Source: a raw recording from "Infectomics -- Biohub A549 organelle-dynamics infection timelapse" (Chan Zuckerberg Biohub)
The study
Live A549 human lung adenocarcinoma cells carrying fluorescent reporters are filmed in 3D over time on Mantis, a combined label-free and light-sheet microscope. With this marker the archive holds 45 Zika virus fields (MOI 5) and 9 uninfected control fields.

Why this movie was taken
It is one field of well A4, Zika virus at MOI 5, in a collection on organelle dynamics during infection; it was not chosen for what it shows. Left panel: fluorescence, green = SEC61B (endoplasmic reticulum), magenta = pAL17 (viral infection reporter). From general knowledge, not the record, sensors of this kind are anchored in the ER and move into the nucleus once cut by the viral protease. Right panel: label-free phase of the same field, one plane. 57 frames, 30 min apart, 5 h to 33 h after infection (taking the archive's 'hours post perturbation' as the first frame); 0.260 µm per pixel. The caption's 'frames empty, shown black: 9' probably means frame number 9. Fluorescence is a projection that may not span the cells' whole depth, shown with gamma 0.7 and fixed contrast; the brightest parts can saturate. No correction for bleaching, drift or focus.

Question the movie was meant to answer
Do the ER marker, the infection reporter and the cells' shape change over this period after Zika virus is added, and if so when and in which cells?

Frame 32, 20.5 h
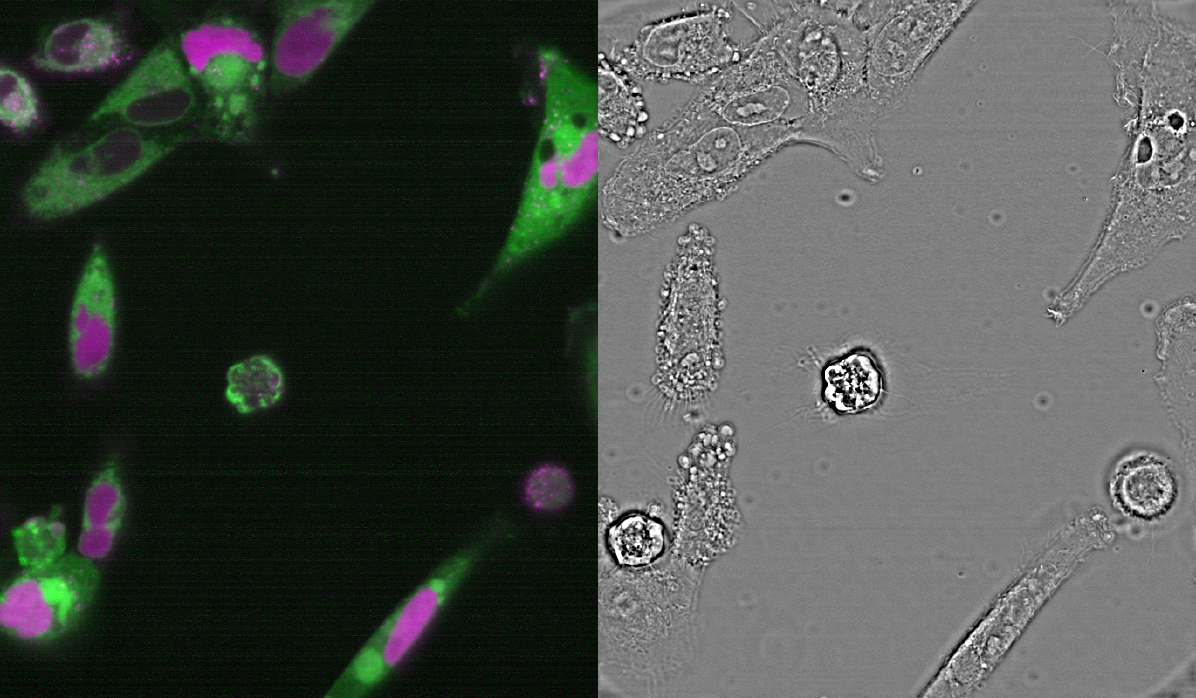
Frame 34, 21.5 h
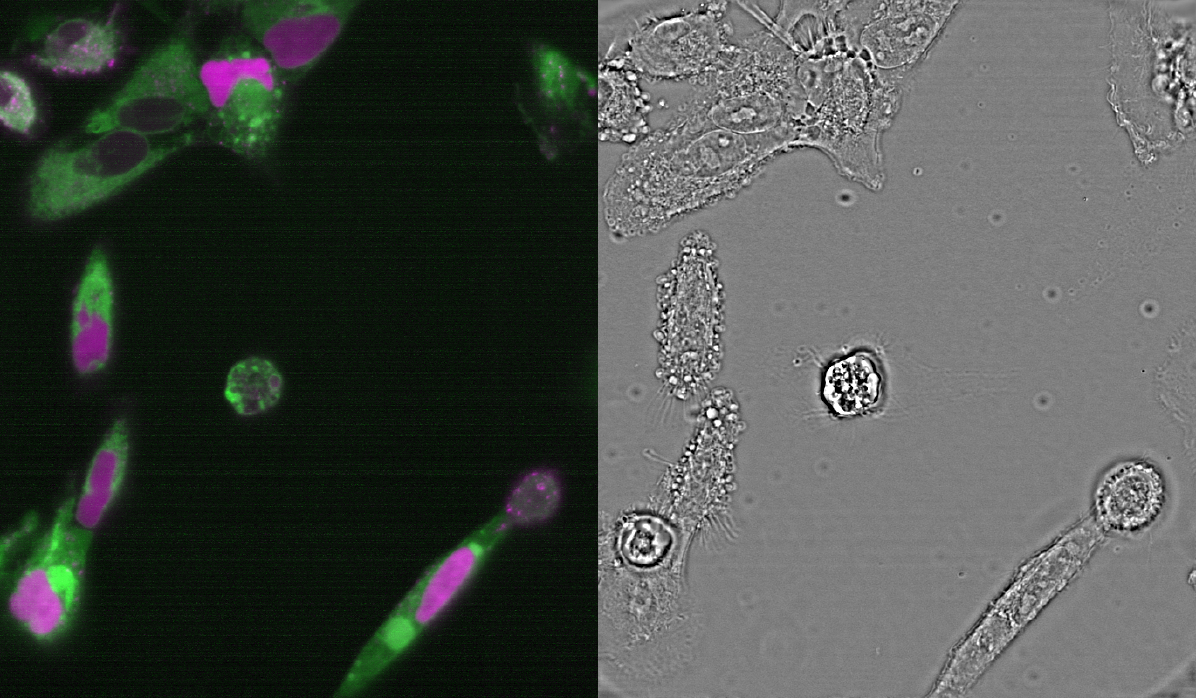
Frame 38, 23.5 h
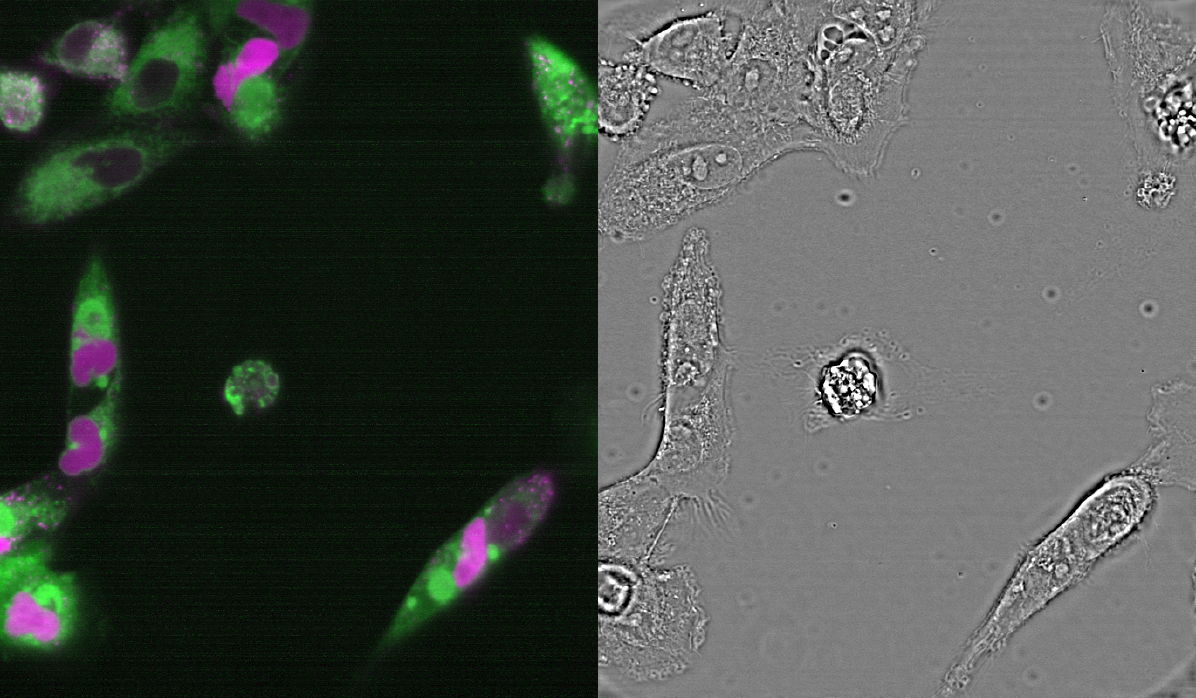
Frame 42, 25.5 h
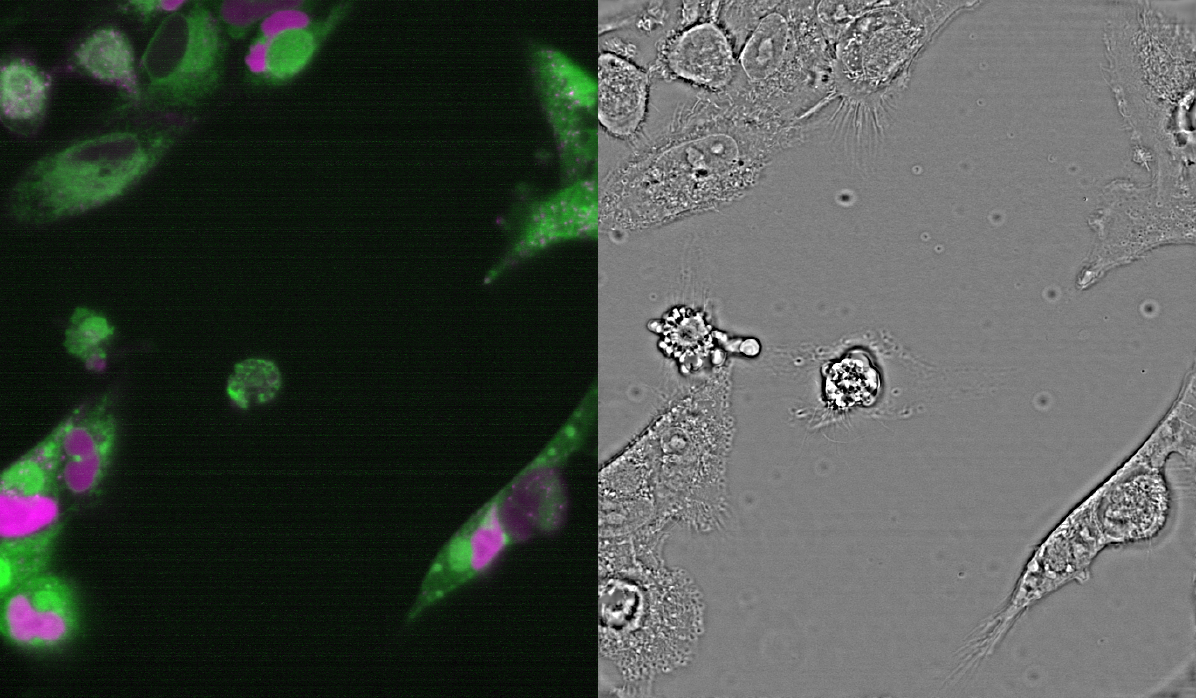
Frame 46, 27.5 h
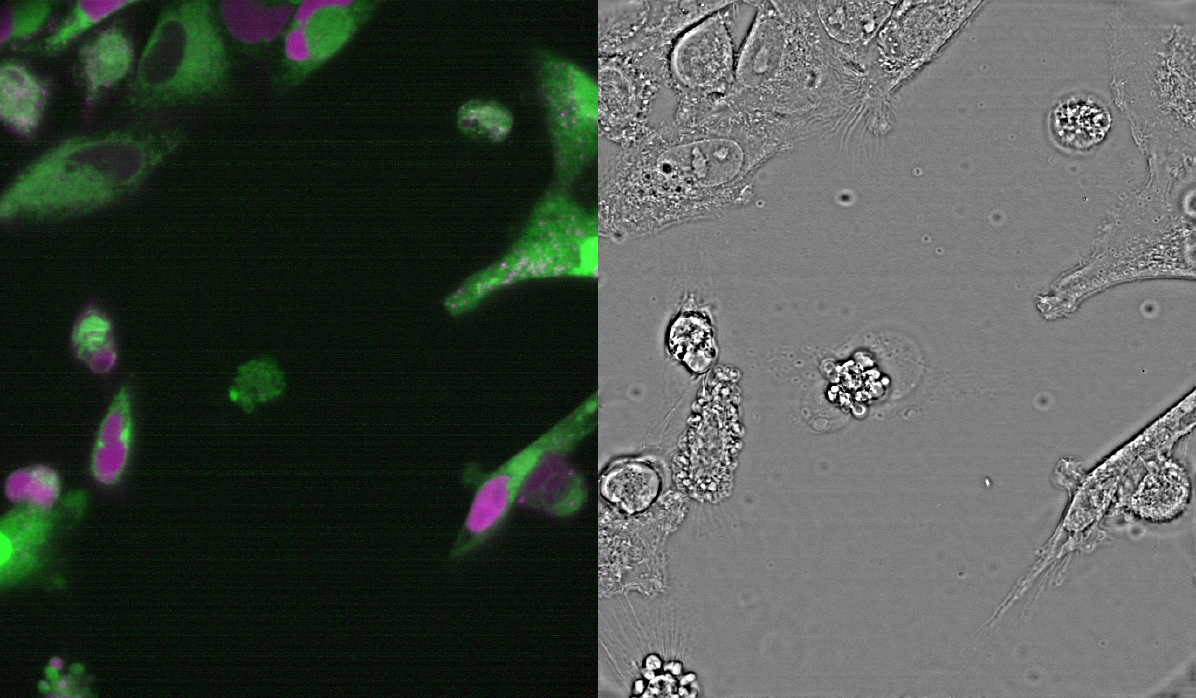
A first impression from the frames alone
Protrusions swap reporters: early ruffles carry pAL17 without SEC61B, late ruffles carry diffuse SEC61B without pAL17. Seen: at 5–10 h the ruffles of the central and left cells are faint pAL17 clouds with almost no SEC61B. In the left-edge neighbour (27.5–31 h) and right-edge cell (24–33 h), ruffles and thin processes are filled by smooth SEC61B signal, with little diffuse pAL17. Nuclei of the lower-left cell (20–24 h) and left-edge neighbour (29–33 h) also appear to carry some SEC61B-channel signal under pAL17. Known: SEC61B is a tail-anchored ER protein and normally lags behind lamellae. Inference: pAL17 leaves the cytosol because the freed reporter is imported, while part of the SEC61B tag becomes soluble through proteolysis, failed membrane insertion or overexpression. If so, SEC61B fluorescence late in infection is not purely ER, which changes how 'ER remodelling' is read. These are different cells, and very bright SEC61B with projection blur could mimic a soluble pool.

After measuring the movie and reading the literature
Ruffle colour change needs no leaking ER marker
Magenta ruffles early and green ruffles late are real, but they belong to different cells, and the diffuse ER-marker signal blamed on infection is already present in some cells before the reporter moves and in uninfected cells, so a leak caused by the virus is not shown.

What could not be tested comes first. There are no single z planes, so soluble tag and projected ER cannot be separated, and no cell was followed from magenta to green ruffles. One prediction of my own reading also failed: outside the main movie, a grey nucleus did not predict green ruffles.

The contrast itself is there. Seven of seven measured ruffles of the central and left cells at frames 1-12 have a green share of 0.05-0.28, and seven of seven of the left-edge neighbour at frames 46-57 have 0.82-0.99. The right-edge region is intermediate (0.64-0.75, five points) and keeps reporter. One faint tip of the left cell at frame 7 was 0.55.

These are different cells. The bottom-right cell already had a green-containing tip at frame 1. The left cell's bilobed daughter, with its reporter in the nucleus, still had tips at 0.29-0.51 late (three of three).

SEC61B-channel signal over nuclei does not require infection. It is raised in 4 of 9 main-movie nuclei at 5.5 h, before the reporter moves, in 5 of 11 control nuclei at 6.5 h and in 7 of 16 at 25.5 h. One control cell held 0.47-0.58 for 10 h. In the left cell's daughters the ratio did not rise (0.25 to 0.20, 0.08 and 0.22). Against this, some late infected nuclei are high: 0.57 and 0.89 in the main movie, three at 0.48-1.12 in B3, and two A3 cells rose from 0.30-0.36 to 0.46-0.51. In A3 absolute nuclear green fell meanwhile, and dense ER masses may overlie others in projection. These leave a small probability for an infection-driven pool.

Time alone also greens the edges. Reporter brightness halves in both control fields, and faint peripheral signal goes from 0.45 to 0.68-0.69 green there, against 0.51-0.71 to 0.79-0.87 in four infected fields.

One infection-linked part remains. Peripheral reporter relative to the adjoining body falls in four of four infected fields, barely in the main one, and rises in two of two controls. Late dark-nucleus cells have greener patches in infected fields than in the control. Both fit the first half of the reader's inference, import of freed reporter, as published for FlavER (PMC9640912); the measured ratio is partly built from imported nuclear signal, so the cause is inferred.

Projection could create the diffuse and nuclear green; it could not create isolated ruffles. The comparison of selected cells could create the apparent swap. The second half of the inference, that SEC61B becomes soluble through infection, is not shown.

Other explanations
1. Infection makes part of the SEC61B tag soluble (first reader), about 10%. For: green late ruffles; main late nuclei 0.35-0.89; 3 of 7 reporter-positive B3 nuclei at frame 42 at 0.48-1.12 (the other 4 at 0.12-0.25, one of these without detectable pAL17, so 3 of 6 with cleaved reporter); two A3 cells rise from 0.30-0.36 to 0.46-0.51 over frames 2-34. Against: the same range in uninfected nuclei; the A3 absolute nuclear G fell (0.24-0.28 to 0.15-0.16), so the ratio rose because the cytoplasm dimmed; the left-cell daughters did not rise (0.25 to 0.20, 0.08, 0.22). Phase-defined lamellar SEC61B rises at least as much in controls (0.014 to 0.055; 0.014 to 0.040) as in infected fields (0.011 to 0.021 main; 0.017 to 0.026; 0.017 to 0.022; 0.016 to 0.021), though growing confluence inflates the controls.
2. Projected ER or blur gives the diffuse green and grey nuclei, with no soluble pool: possible for any of them, about 40% for that sub-question. Cannot be run here. Isolated ruffles far from bright mass are not explained by blur.
3. Bleaching or loss of pAL17 plus debris and patch bias only, about 20%. For: the control drift. Against: the named late ruffles have about tenfold more G, not only less M.
4. Magenta-to-green bleed: unlikely; a bright reporter nucleus reads 0.08 in green.

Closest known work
Nearest, PMC9640912 (opened, passages read): FlavER, an ER-anchored reporter with an ER marker in dengue-infected U2OS cells. Same: reporter leaves the ER for the nucleus, mock cells do not, perinuclear ER signal rises. Differs: dengue; no ruffles or diffuse ER marker in the passages read. What is left as new: only the description of ruffle colour, with no new mechanism shown.
PMC5850402 (opened, passages read): ZIKV-NLS-GFP reporter in A549 cells, nuclear translocation, then death. Same virus and cell line; no ER-marker leak in passages read.
PMC10754076 (opened, passages read): ER converges to perinuclear compartments in Zika infection; no soluble ER-marker pool in passages read.
PMC4582399, PMC12393879 (search opening only) and PMC7317852 (search opening only): SEC61B mRNA at the ER; tag-dependent trafficking of emerin; reflux of luminal reporters to cytosol in stressed yeast. Leads only.

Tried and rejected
Automatic nucleus tracking in A2_fov7, B3 and main: the markers jumped between cells (overlay seen), so none of its numbers are used; followed cells are the hand-placed 1 control and 2 A3. Nuclear type as predictor of ruffle colour: failed in the control and B3. Patch detector: its summed threshold trades G against M and it includes debris and gaps in confluent controls. Phase-defined lamella: biased by control confluence. Correlation of patch and owner colour: present early in the other infected fields (r 0.42-0.68), 0.31 in main, about zero late. Background boxes in a check contained a cell; only the saturation counts are used. Nuclei were not sampled blindly. Frame 9 is empty and excluded.

